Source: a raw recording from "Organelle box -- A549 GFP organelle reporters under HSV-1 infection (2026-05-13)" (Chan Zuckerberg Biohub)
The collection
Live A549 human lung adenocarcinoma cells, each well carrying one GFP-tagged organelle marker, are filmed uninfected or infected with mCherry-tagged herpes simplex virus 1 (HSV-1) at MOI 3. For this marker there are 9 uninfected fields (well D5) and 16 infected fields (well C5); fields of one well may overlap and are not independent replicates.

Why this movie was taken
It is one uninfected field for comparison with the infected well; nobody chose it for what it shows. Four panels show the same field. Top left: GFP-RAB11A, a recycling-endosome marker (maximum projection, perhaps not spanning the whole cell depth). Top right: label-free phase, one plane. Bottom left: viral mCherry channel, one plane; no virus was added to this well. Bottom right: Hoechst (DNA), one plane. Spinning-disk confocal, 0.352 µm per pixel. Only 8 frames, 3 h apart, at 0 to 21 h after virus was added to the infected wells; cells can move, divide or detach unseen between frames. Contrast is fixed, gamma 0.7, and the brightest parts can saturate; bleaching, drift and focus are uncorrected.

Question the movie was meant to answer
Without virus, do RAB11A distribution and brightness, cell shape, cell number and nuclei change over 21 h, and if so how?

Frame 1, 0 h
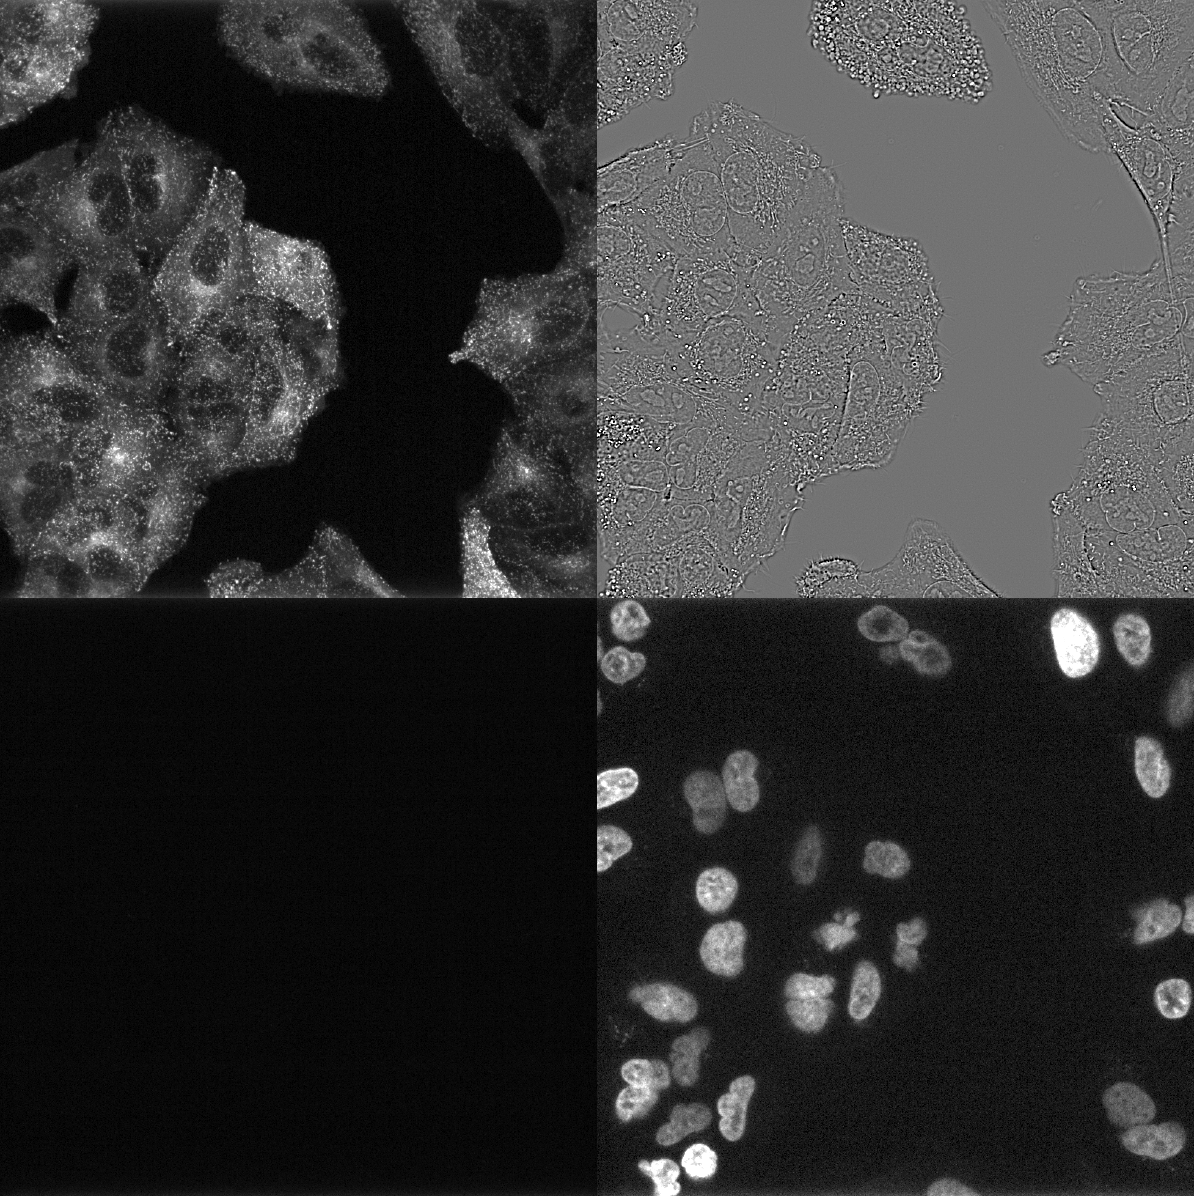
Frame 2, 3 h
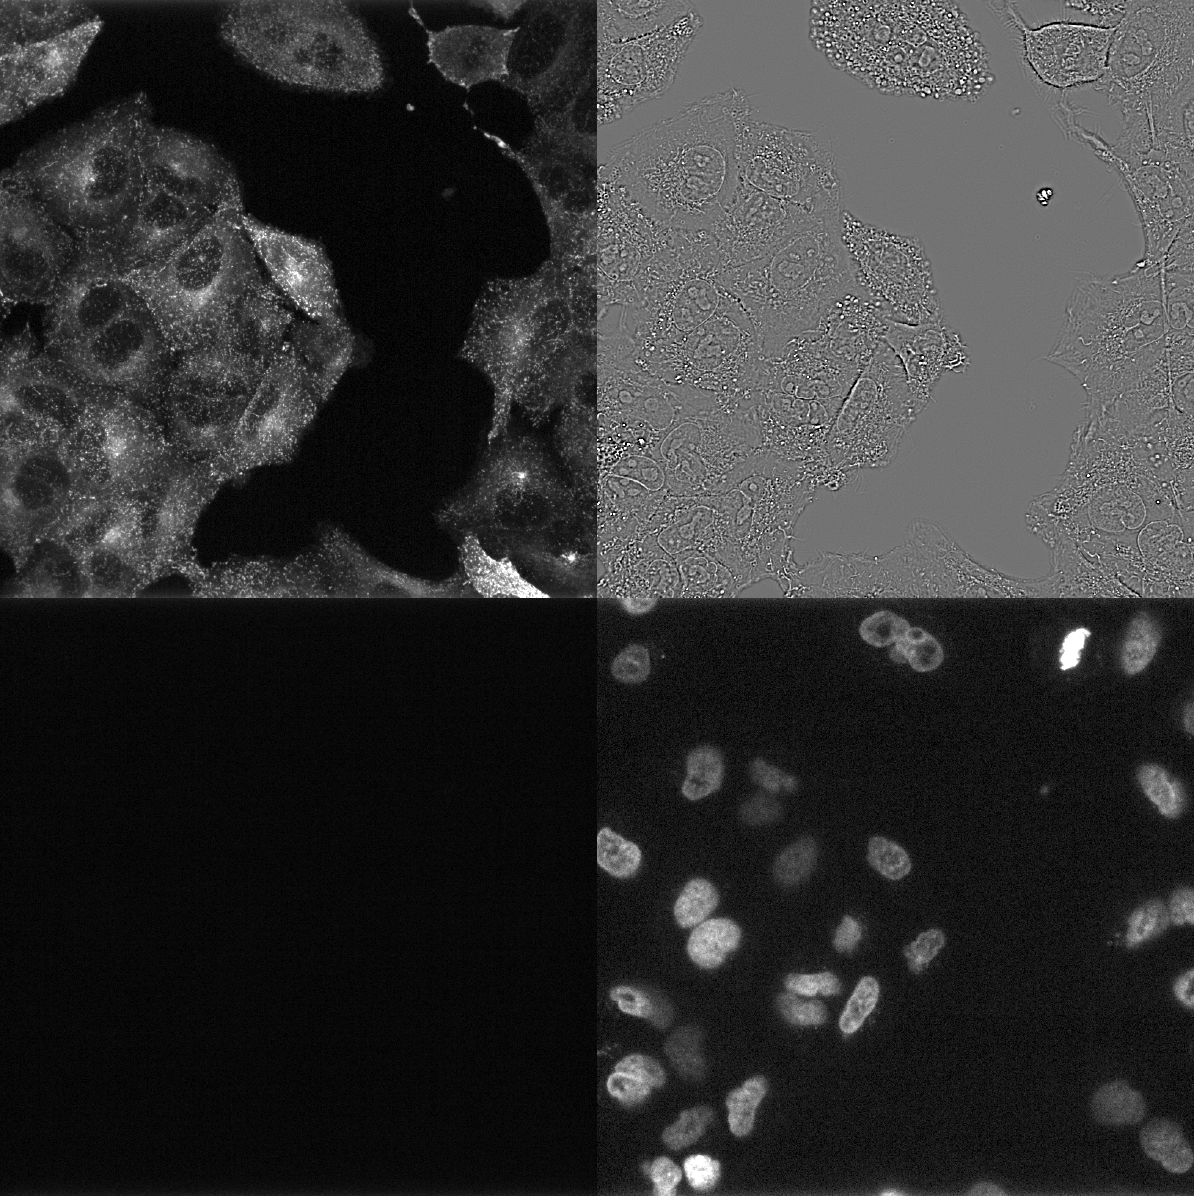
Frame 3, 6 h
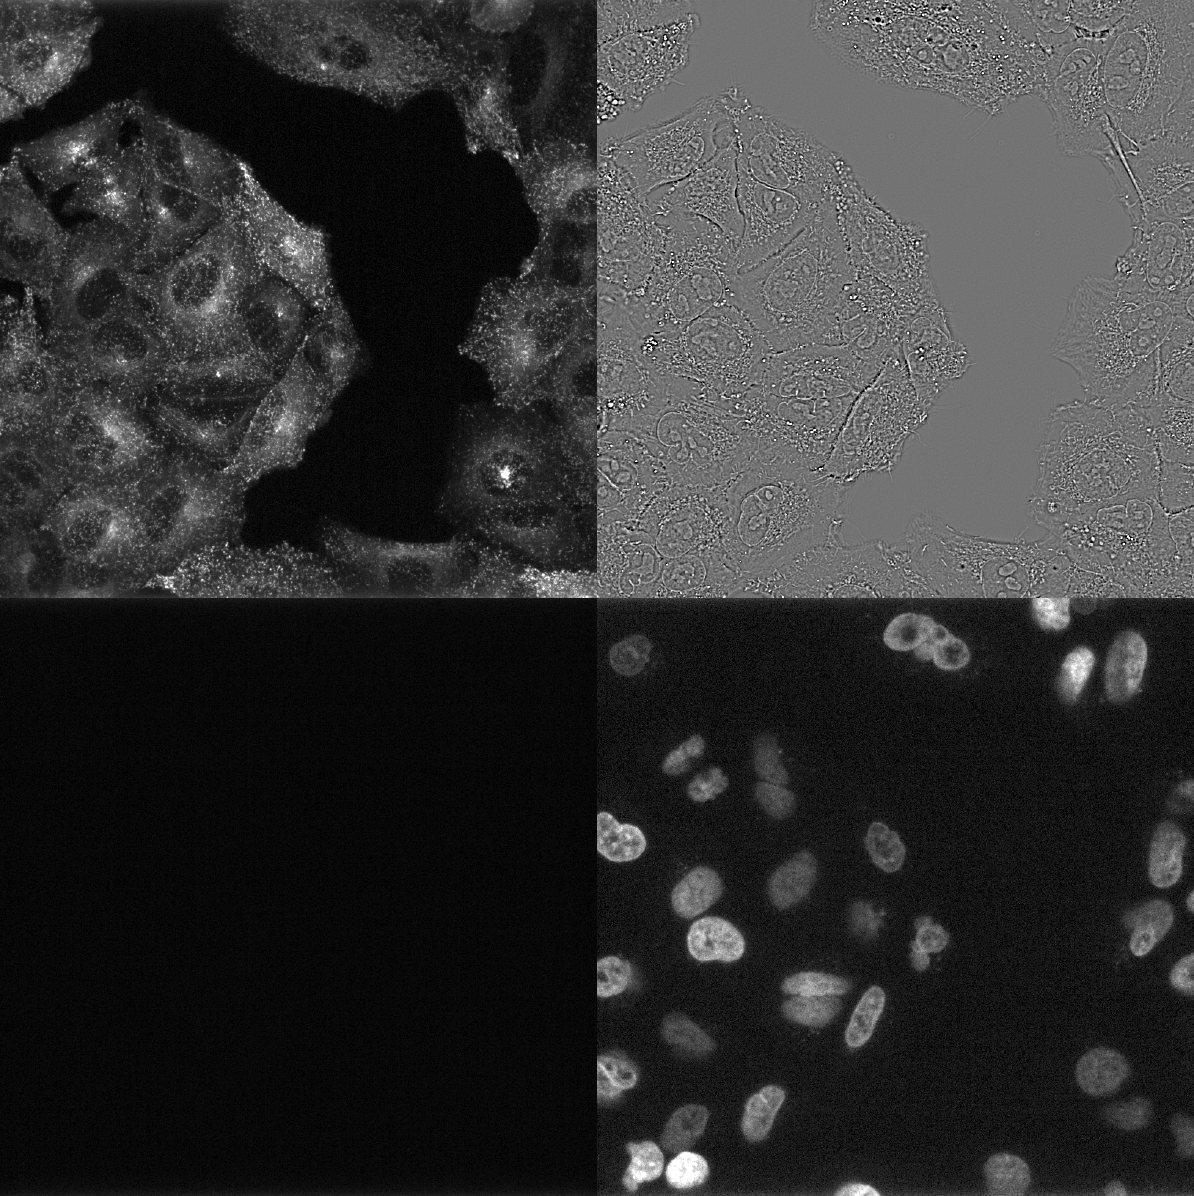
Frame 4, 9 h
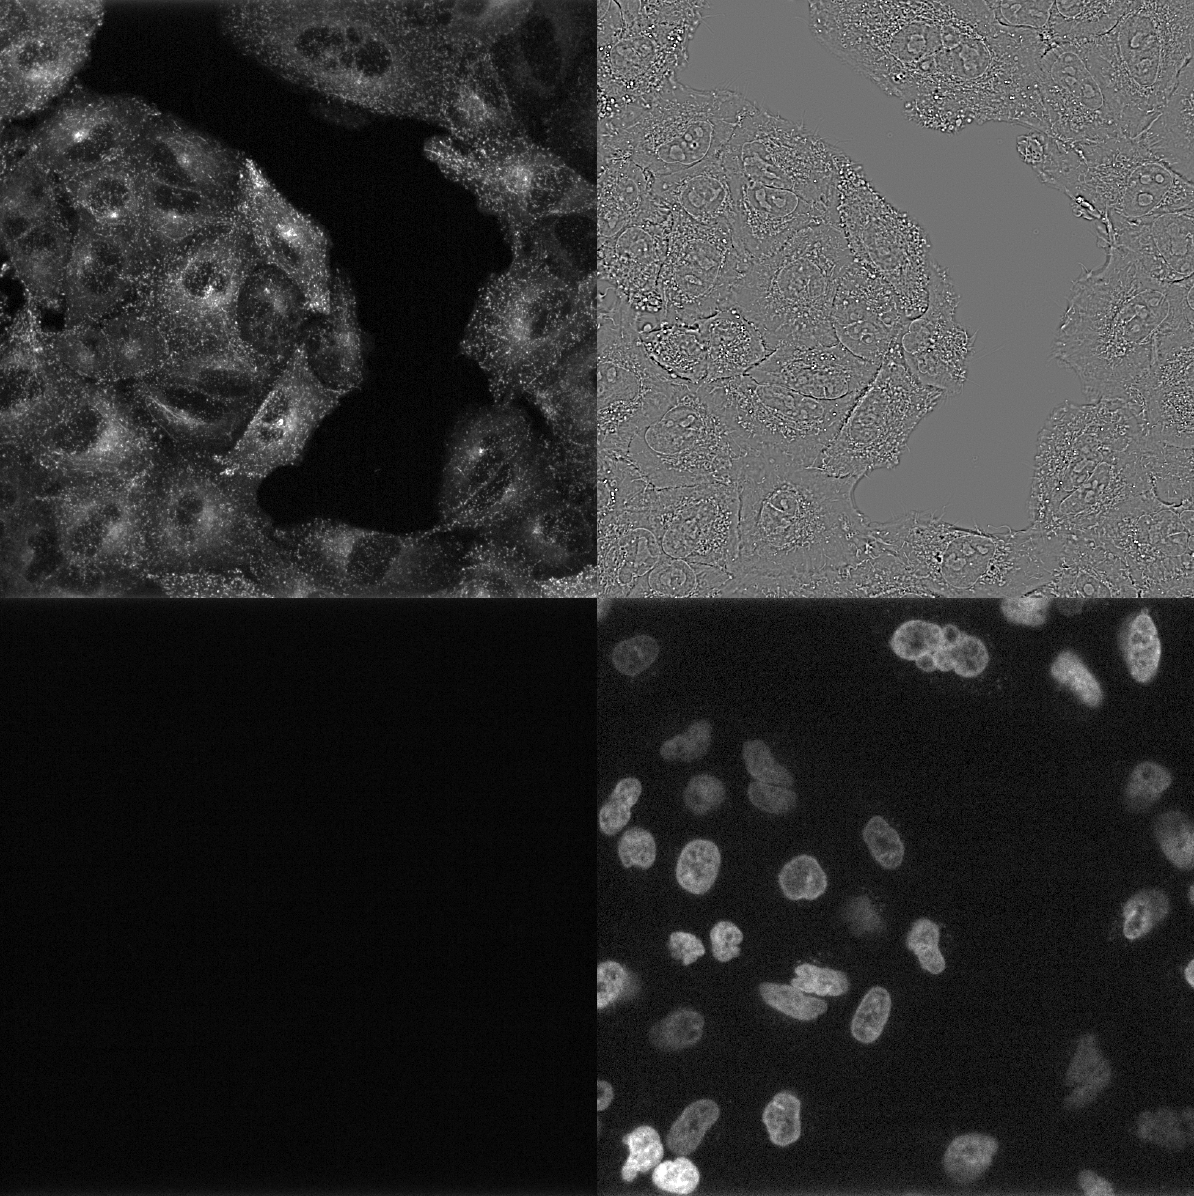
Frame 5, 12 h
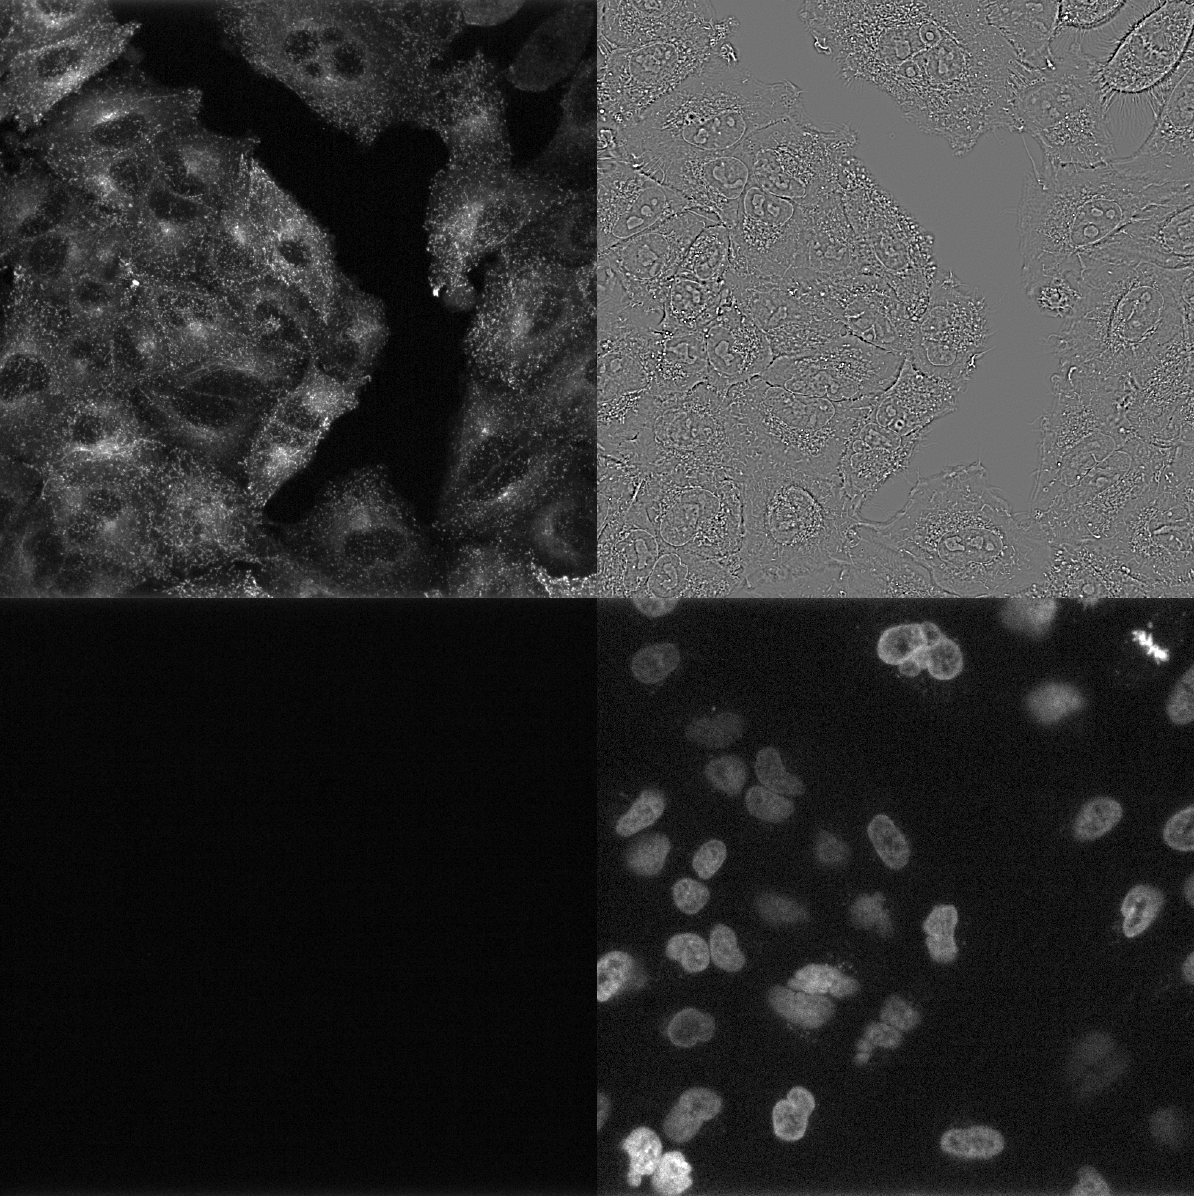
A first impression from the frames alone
A binucleate cell with persistent rounded DNA bodies seems to condense all its chromatin together as scattered clumps while staying spread. Frames: two nuclei with smaller DNA bodies share one outline from 0 to 18 h. The bodies become rounder and more separate by 15 h. At 21 h both nuclei and bodies are replaced by dense, scattered clumps in a retracted but still broad, polygonal cell with diffuse RAB11A. Established: binucleate cells can enter multipolar mitosis, and micronuclear chromosomes can condense abnormally. Inference: main nuclei and micronuclei entered M phase together, with some clumps possibly mis-condensed micronuclear chromatin. The bodies' persistence over at least 18 h argues against a transient post-mitotic shape. Death remains possible because the movie ends here.

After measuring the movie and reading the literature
A many-nucleus cancer cell probably starts dividing while spread
One uninfected lung cancer cell that had carried two large and about three small nuclei for at least 18 hours had its visible DNA condensed into clumps in the last frame; it was most likely entering an abnormal cell division and not dying, but its outcome was not filmed, and such divisions of multinucleate cancer cells are already known.

The deciding evidence is missing: the movie ends at the condensed frame and carries no mitotic or death marker. What follows is inference from one cell.

From 0 to 18 h one outline contains two large nuclei and about three smaller DNA bodies. At 18 h RAB11A is reduced over each small body, GFP generally rises at the seams, and phase shows boundaries. Against their being separate, Hoechst rims touch or overlap and the middle body is not GFP-excluded at 15 h. The complex is several times the size of the few round single nuclei measured and grows over 18 h, which fits polyploidy but could partly be flattening or focus.

At 21 h no nuclear outline remains in the plane. Three large clumps and a few smaller ones fill a 22 x 19 µm patch. The bright-pixel share of DNA signal, 54%, is close to a same-frame metaphase, 52%. RAB11A loses puncta at unchanged mean intensity, although this measure overlaps between mitotic and interphase cells. The edge is bright and straight with retraction fibres, without blebs or collapse.

The first reader left death open, partly because the cell had not rounded. In 18 of 18 hand-picked condensed figures with a following frame, the clumps were gone 3 h later with interphase nuclei at or near the site. Most were ordinary mitoses, so the useful ones are two large, polygonal, spread cells with disordered clumps in D5_7 and D5_5; two of two were replaced by two interphase nuclei. Both started with a single nucleus, so no multinucleate outcome was seen. I put M phase at about 93%.

The more interesting part cannot be shown. Whether small and main nuclei condensed together is limited by the 3 h interval. Faint patches might be poorly condensed micronuclear chromatin, but the intermediate-intensity share (27%) is close to an ordinary metaphase (25%), so defocus suffices. Three clumps suggest multipolarity at about even odds. In three other control movies no multinucleate cell was seen to condense.

The record has no paper and does not mention this. It is known biology: multinucleate lung carcinoma cells filmed entering multipolar mitosis (PMC4891019), most induced binucleate H1299, HCT116 and HeLa cells entering mitosis (PMC3208627), micronuclei lost to view among condensing chromosomes (PMC2851613), and delayed micronuclear condensation (PMC6505630). What remains is one clear, ordinary example in an untreated well.

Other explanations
Apoptosis or mitotic catastrophe already under way (about 6%). For: clumped bright DNA, last frame, multinucleate cells may die after mitotic entry. Against: irregular bar-like clumps instead of smooth round fragments, no blebs or collapse; 2 of 2 large look-alikes were followed by interphase nuclei. Not tested: no dying nucleus was measured as a positive control, so death morphology here is judged from general knowledge.

Mis-condensed micronuclear chromatin as some of the clumps (about 15%). For: fainter patches between the clumps; delayed condensation is published. Against: 27% of signal is at intermediate level here and 25% in an ordinary metaphase; defocus suffices, and no clump can be traced to a body.

Bodies are lobes of the two nuclei (about 15% for all, higher for the middle one). For: touching rims, middle body not GFP-excluded at 15 h. Against: separate GFP holes, phase seams, relative movement. Mitosis stands either way.

Artefact, focus change or another cell moving in (about 1%). Against: same position, all three channels change together, neighbouring nuclei normal in that frame.

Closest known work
Nearest opened: PMC4891019 (passages): time-lapse caption describes a multinucleate and a binucleate LC-HK2 lung carcinoma cell entering multipolar mitosis. Same: behaviour and tissue type. Differs: asbestos-treated, outcome seen. Figure not viewed.

PMC3208627 (opened, passages): 91% of HCT116, 89% of H1299 (lung) and 86% of HeLa induced binucleate cells entered mitosis, bipolar or multipolar. Differs: cytochalasin-induced, H2B label, outcome seen.

PMC6505630 (opened, passages): in PtK1 the micronuclear chromosome often condenses late, mingles with the others and missegregates. Closest to the mis-condensation idea; tracked by photoactivation.

PMC2851613 (opened, passages): HeLa micronuclei persist up to one cell cycle and become hard to trace among condensing chromatids. Differs: hydroxyurea.

PMC7502055 (opened, passages): most micronuclei persist, a minority reincorporate at mitosis.

PMC6679434 (opened, passages): fates of micronuclei through HeLa mitosis.

PMC6199859 (opened, passages): staurosporine-induced polynucleate A549 giants, reported in treated but not untreated cultures.

PMC6721694 (opened, passages): multipolar divisions of polyploid cancer cells after heat.

PMC9957731 (abstract only): multipolar endomitosis and micronuclei in polyploid giant cancer cells.

Left as new: only the circumstance, 1 untreated A549 cell seen with RAB11A and still spread; no new mechanism.

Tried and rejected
Watershed splitting of the DNA bodies merged them, so hand-placed centres and line profiles were used. Whole-cell area by GFP threshold merged neighbours. RAB11A granularity alone is not diagnostic: mitotic 0.151-0.337 overlaps interphase medians of 0.232-0.249. Ploidy from saturated single-plane Hoechst was rejected as a firm number. The edge-sharpness search found this cell and visible mitoses but also bright interphase nuclei and cytoplasmic Hoechst spots. No apoptotic positive control was measured. The 18 events of a check were hand-picked from condensed figures already seen, not an exhaustive census.

Could raw-data processing have made it? The GFP is a maximum projection, so cytoplasm above or below can hide or fake exclusion (the middle body at 15 h) and flatten puncta differences. Hoechst is one plane, so faint patches, the count of bodies and clumps, and the missing small nuclei at 21 h may be sectioning effects. Gamma and saturation exaggerate brightness. None of these would by itself turn five smooth bodies into irregular saturated clumps while phase and GFP change too. The 3 h interval hides the order of condensation.

